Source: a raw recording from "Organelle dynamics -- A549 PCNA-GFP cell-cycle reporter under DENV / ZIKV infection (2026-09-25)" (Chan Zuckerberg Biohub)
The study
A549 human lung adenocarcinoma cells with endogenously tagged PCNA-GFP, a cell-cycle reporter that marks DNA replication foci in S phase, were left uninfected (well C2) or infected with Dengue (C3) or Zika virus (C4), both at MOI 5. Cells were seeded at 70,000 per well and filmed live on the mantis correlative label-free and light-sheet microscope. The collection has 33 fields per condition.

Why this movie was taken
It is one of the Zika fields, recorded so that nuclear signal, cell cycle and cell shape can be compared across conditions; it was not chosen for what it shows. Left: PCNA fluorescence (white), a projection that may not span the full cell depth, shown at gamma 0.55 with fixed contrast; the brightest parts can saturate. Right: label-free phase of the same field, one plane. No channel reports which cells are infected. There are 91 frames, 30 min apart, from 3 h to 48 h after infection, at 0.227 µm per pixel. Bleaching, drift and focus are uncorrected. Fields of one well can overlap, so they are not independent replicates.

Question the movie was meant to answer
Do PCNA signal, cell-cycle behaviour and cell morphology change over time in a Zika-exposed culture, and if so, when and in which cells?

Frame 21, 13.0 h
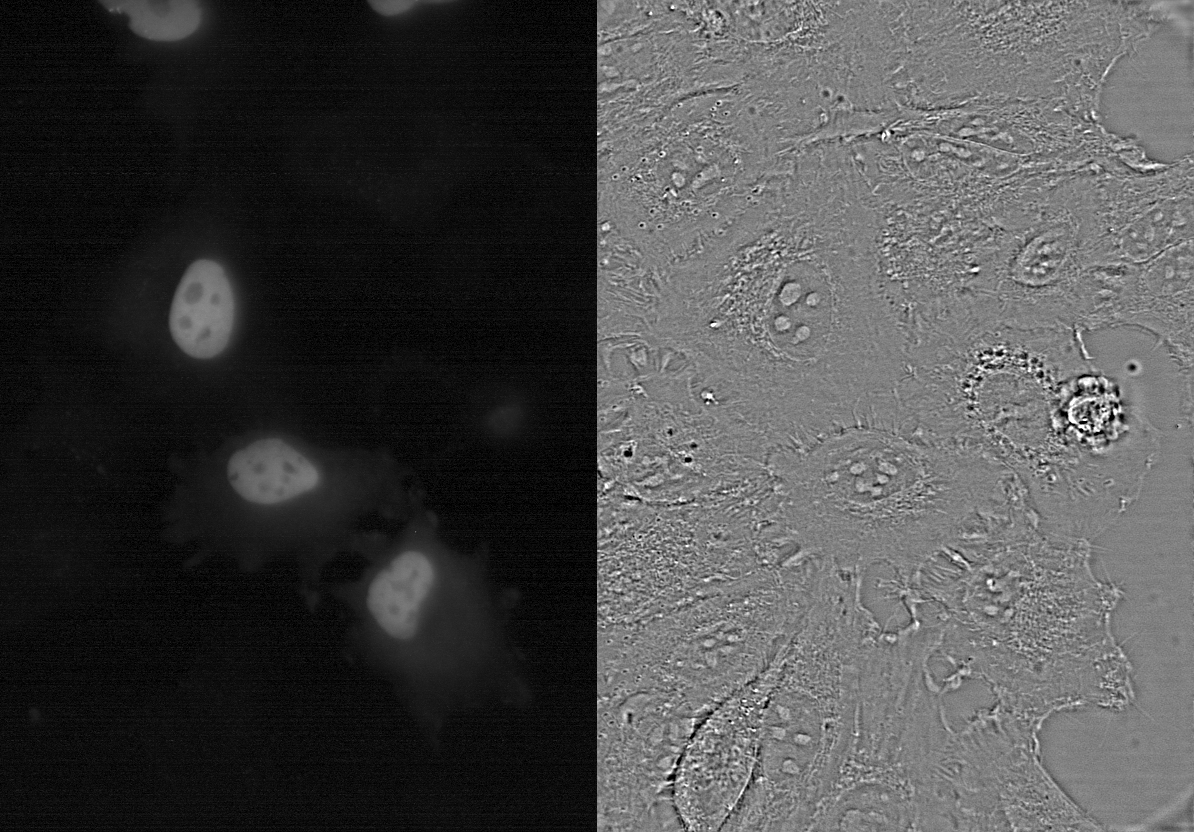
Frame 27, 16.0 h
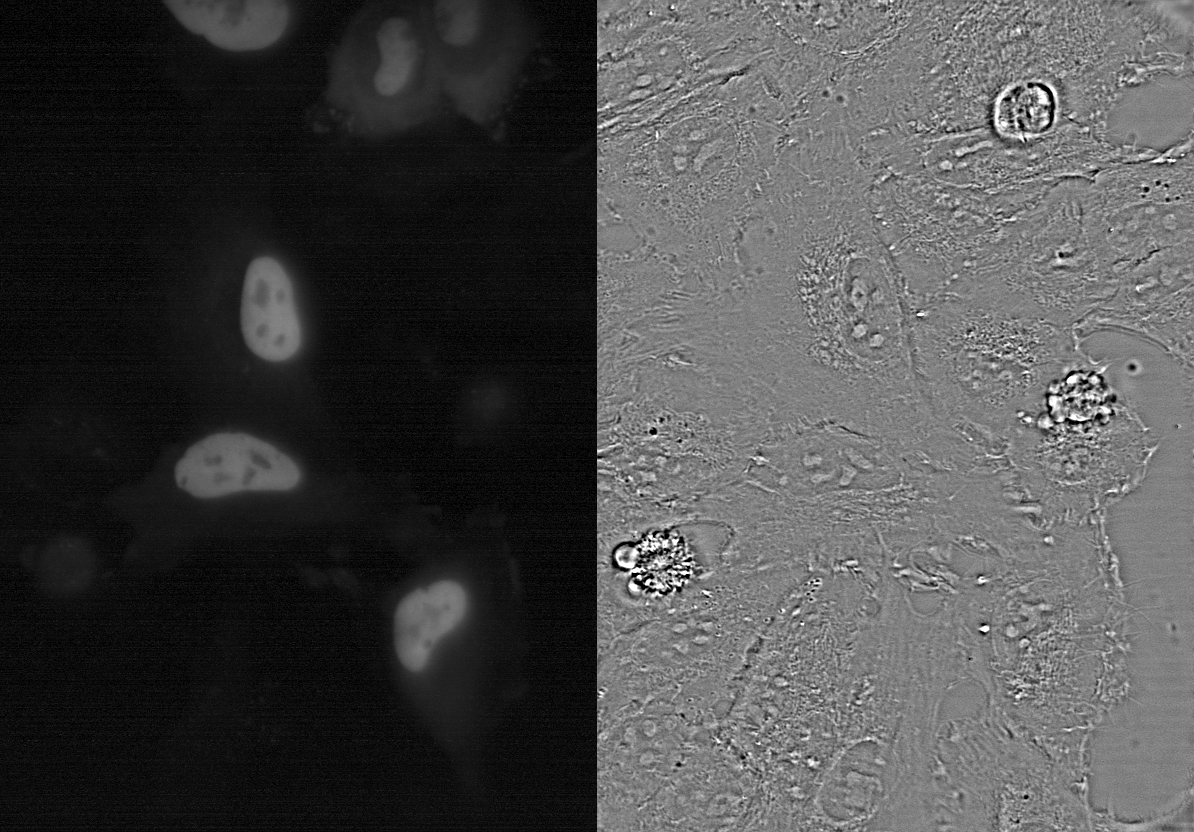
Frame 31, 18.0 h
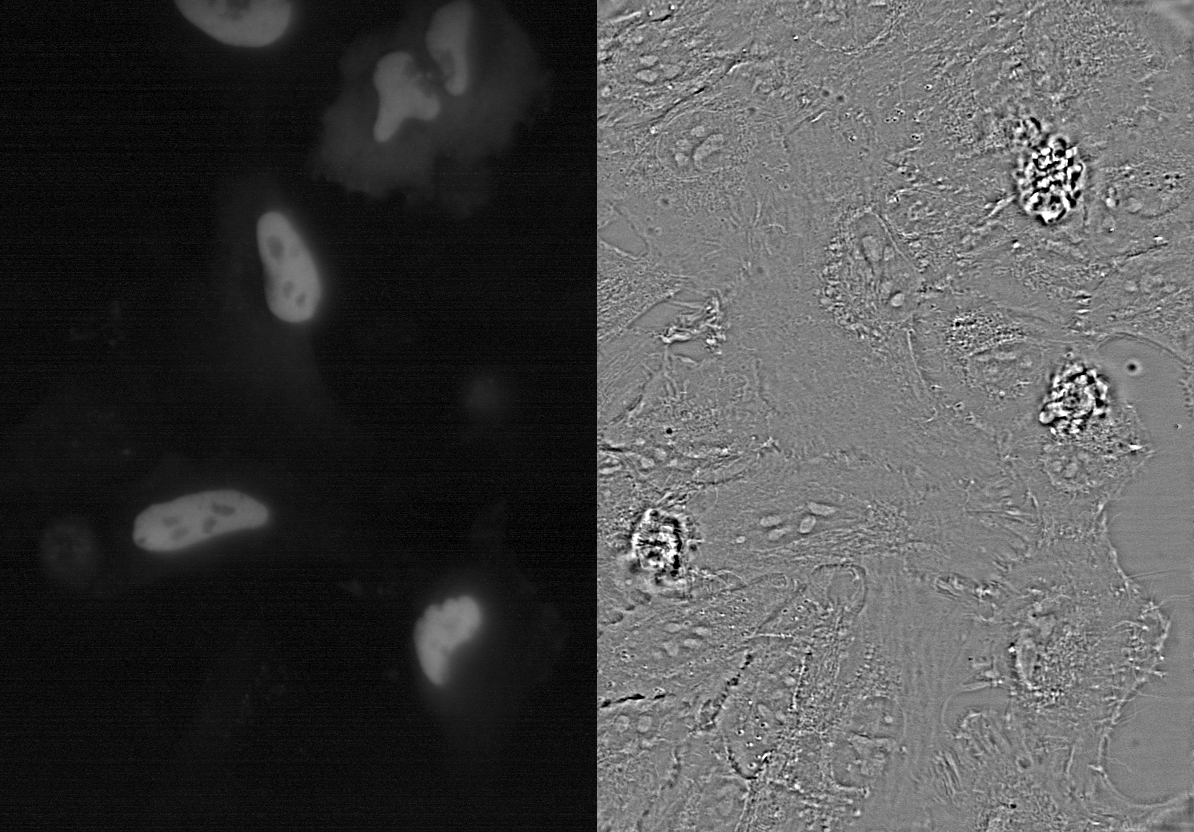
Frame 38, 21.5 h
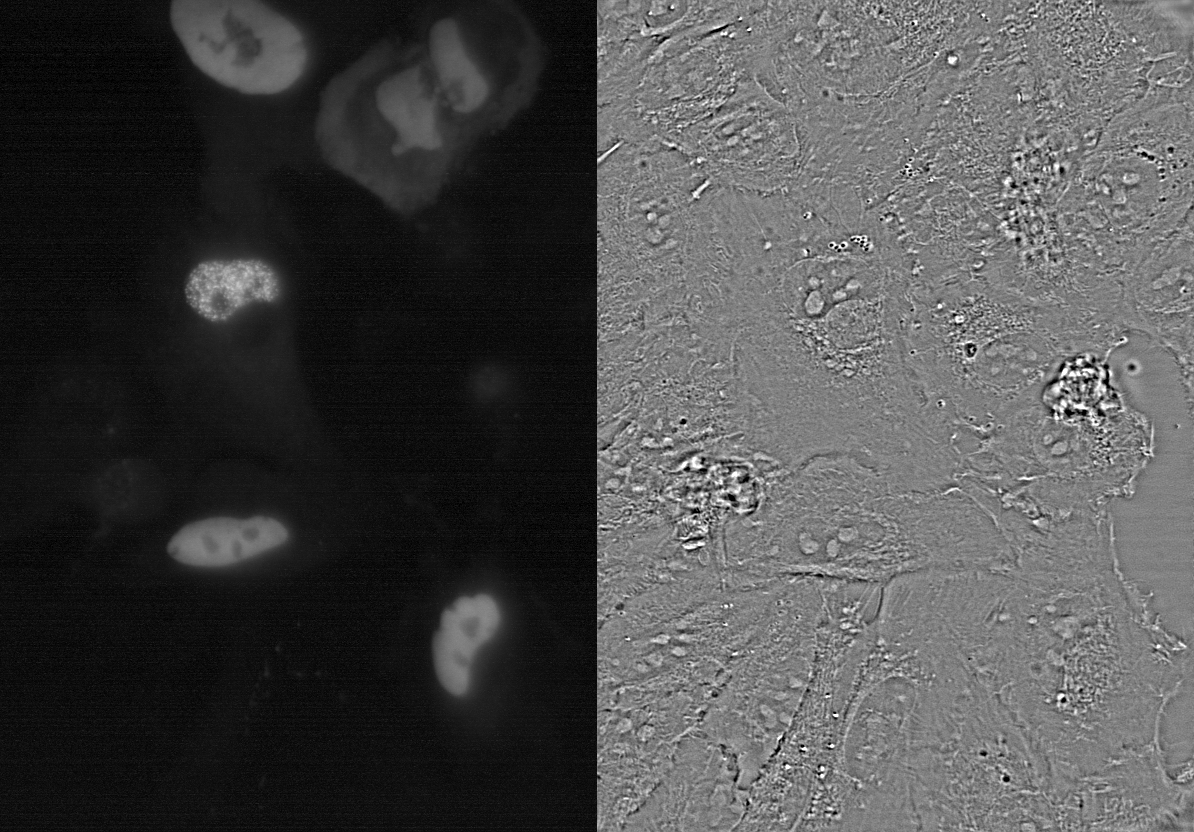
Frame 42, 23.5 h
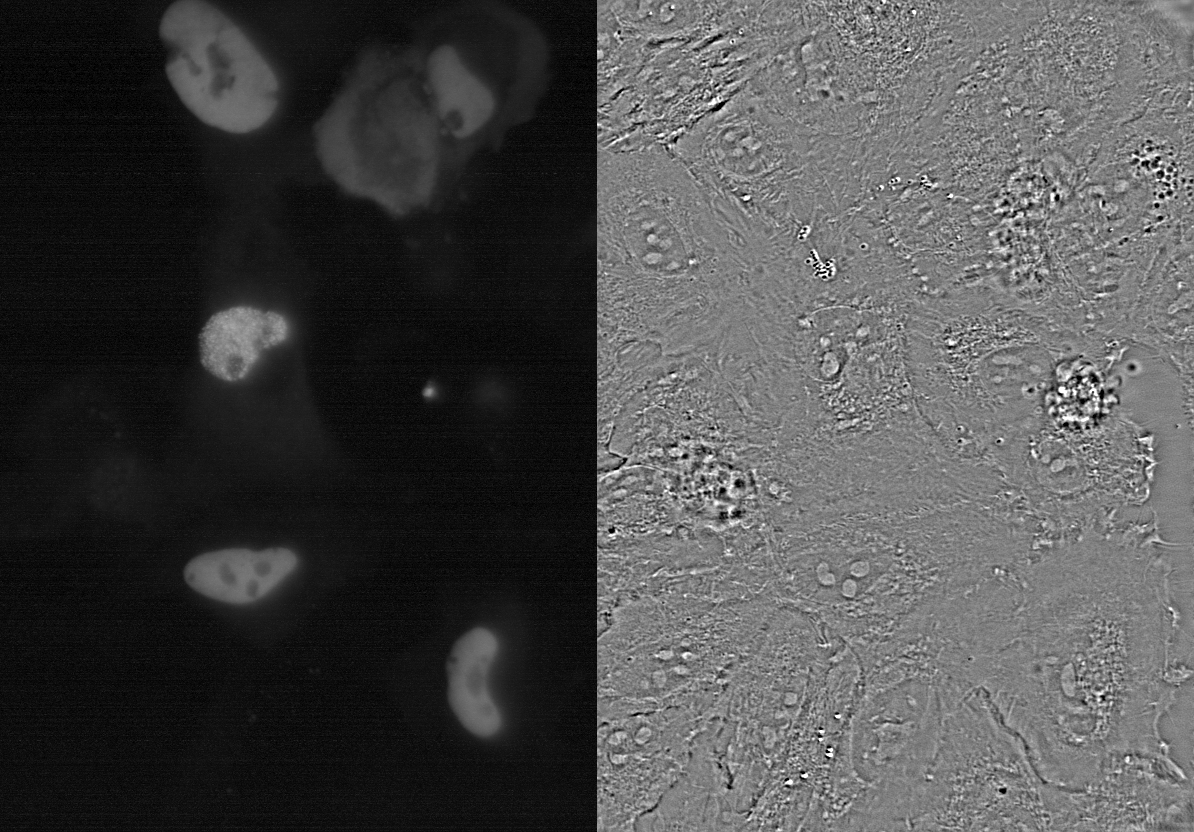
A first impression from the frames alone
About 20 h smooth, very large nucleus after S phase, ending in death without mitosis. Frames: this nucleus loses its last bright foci at about 13 h. It is then smooth in every frame until 32.5 h, measures over 440 µm² by the notes, and fragments at 33 h. Uninfected cells of this experiment reached mitosis about 2.5–6.5 h after foci vanished. Known: smooth PCNA after late-S foci indicates G2, or exit from G2 into a 4N non-cycling state. Inference: a sustained G2 checkpoint hold or G2 exit, possibly from DNA damage or infection, preceded death. It is the clearest cell-cycle departure in the field, but it is one cell with unknown infection status.

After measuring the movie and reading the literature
One cell stalls after DNA copying, then dies
In a Zika-exposed culture, one cell (of 8 followed from the end of DNA copying in the Zika fields) did not divide but kept a quiet nucleus for about 20 hours and then died, whereas all 19 such events in uninfected fields led to division within 7 hours; whether the virus caused this is untested.

A dividing cell copies its DNA, pauses briefly in G2 and enters mitosis. PCNA shows this as coarse spots late in S phase, sudden release into a smooth nucleus, then spreading through the rounded cell when the nuclear envelope opens.

One cell at the top edge took the first two steps and never the third. The tests that would say why (DNA content, cyclin B1, p21, gammaH2AX, viral antigen) cannot be run on these movies, and the group comparison that can be run does not support a viral effect.

What is seen: coarse spots at 12.5 h are all but gone at 13 h. Spot contrast falls from 2.61 to 0.23 and stays at or below 0.26 to 32.5 h. At 33 h PCNA clumps and the cell rounds and blebs. The nucleus was detected in every half-hour frame from 10.5 to 32.5 h, so a division, which elsewhere leaves dim daughters for hours, was very unlikely to be missed. The border cuts it for most of this time; it is nearly whole around 21.5-25.5 h, about 500 um2 and smooth. The projection may miss depth and the display may hide faint spots, but the same display shows bright spots half an hour before.

How unusual is it? In three uninfected fields 19 of 19 foci-loss events led to mitosis, median 2 h, longest 7 h. One of those nuclei was as large and dim, so size does not explain the hold. In Zika fields 7 of 8 events also entered mitosis on time, two of them losing foci later in infection than this cell. One in eight against none in 19 gives p = 0.30. Several further Zika-field cells were ambiguous or left the field, including one nearly smooth for about 9 h, and were not counted.

The first reader's reading of a G2 hold or exit from G2 is well supported, with 4N content inferred. Its causes are not. Death is not particular to this state: other Zika-field cells died after mitosis or with S-phase foci, at times matching published Zika killing of A549 cells. A DNA-damage checkpoint is disfavoured, because A549 cells are reported to gain no Zika-induced double-strand breaks and infected neural progenitors do not activate Chk1/Chk2 and enter mitosis unscheduled.

The nearest known work is damage-induced bypass of mitosis (PMC12316910) and Vpr G2 arrest. What is left as new is one example in a Zika-exposed A549 culture; no paper accompanies the record, and the search was limited. The archive's lineage tracks for all fields could settle the rate.

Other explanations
1. Sporadic G2 arrest or exit unrelated to Zika, about 50%. For: one cell, p = 0.30, infection unknown. Against: 0 of 19 uninfected events did it, and an equally large, dim uninfected nucleus dispersed PCNA about 2 h after losing foci.
2. Infection blocks mitotic entry by general stress without DNA damage, about 25%. For: some Zika-field cells also show drawn-out, fading S foci without division (main t0, C4_0199 t5, t22). Against: 7 of 8 Zika-field events entered mitosis on time, including the two that lost foci later than this cell (21.5 and 23.5 h).
3. DNA-damage checkpoint or p53/p21 G2 exit, about 15%. For: known to give this fate. Against: Zika is reported not to induce double-strand breaks in A549; Chk1/Chk2 not activated in Zika-infected neural progenitors.
4. Missed mitosis, identity swap or focus artefact, under 4%. Against: detection in every frame, sharp nucleoli.
5. Replication continuing unseen (outside the border, outside the projection, or too faint), about 6%. Against: nearly whole nucleus smooth at frames 38-46.

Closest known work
Nearest: PMC12316910 (opened at matched passages): DNA damage in G2 makes RPE1 cells bypass mitosis into a tetraploid G1-like arrest through p53/p21; without p53 or p21, G2 is held up to about 20 h, then mitosis. Same: post-S cells that do not divide for many hours. Differs: induced damage, no virus, not interphase death.
PMC3899331 (opened): live imaging of HIV Vpr G2 arrest, then prolonged mitosis and apoptosis; apoptosis seldom in S or G2. Differs: here death comes directly from interphase.
PMC9093132 (opened): Zika in neural progenitors gives unscheduled mitosis and mitotic catastrophe, the opposite direction.
PMC9606669 (opened): Zika does not induce double-strand breaks in A549 at 24 h.
PMC9431523 (opened): Zika-infected A549 decline from about 24 h, detached by about 60 h; matches the time of death.
PMC5464964 (opened, no passage matched): endogenous PCNA as a cell-cycle reporter.
Abstracts only: PMC5473577 (rotavirus S/G2 arrest), PMC5133962 (Zika activates p53 in progenitors), PMC5418196 and PMC6156224 (exit from G2 after damage).
What is left as new: only a single-cell example, in a Zika-exposed A549 culture, of a long post-S hold ending in interphase death.

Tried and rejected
Hidden mitosis, track swap, repeated frames, saturation, bleaching, defocus: none found. Large nuclei generally failing to divide: rejected, a large uninfected nucleus reached mitosis about 2 h after foci loss. A general block in Zika fields: came out against, 7 of 8 events entered mitosis, one of them (C4_0398 t3) with badly deteriorating daughters. Long smooth nuclei as such: rejected as evidence, since uninfected daughters can stay smooth 20-25 h after mitosis; only cells with witnessed foci loss were counted. Ambiguous and cut-off cells were left out of the 8, which could bias the rate either way. The 504 um2 area of C2_0395 t6 was rejected because two nuclei merged. Automatic tracks swap after division; they served only to crop strips and event times were read by eye, unblinded, to about one frame.

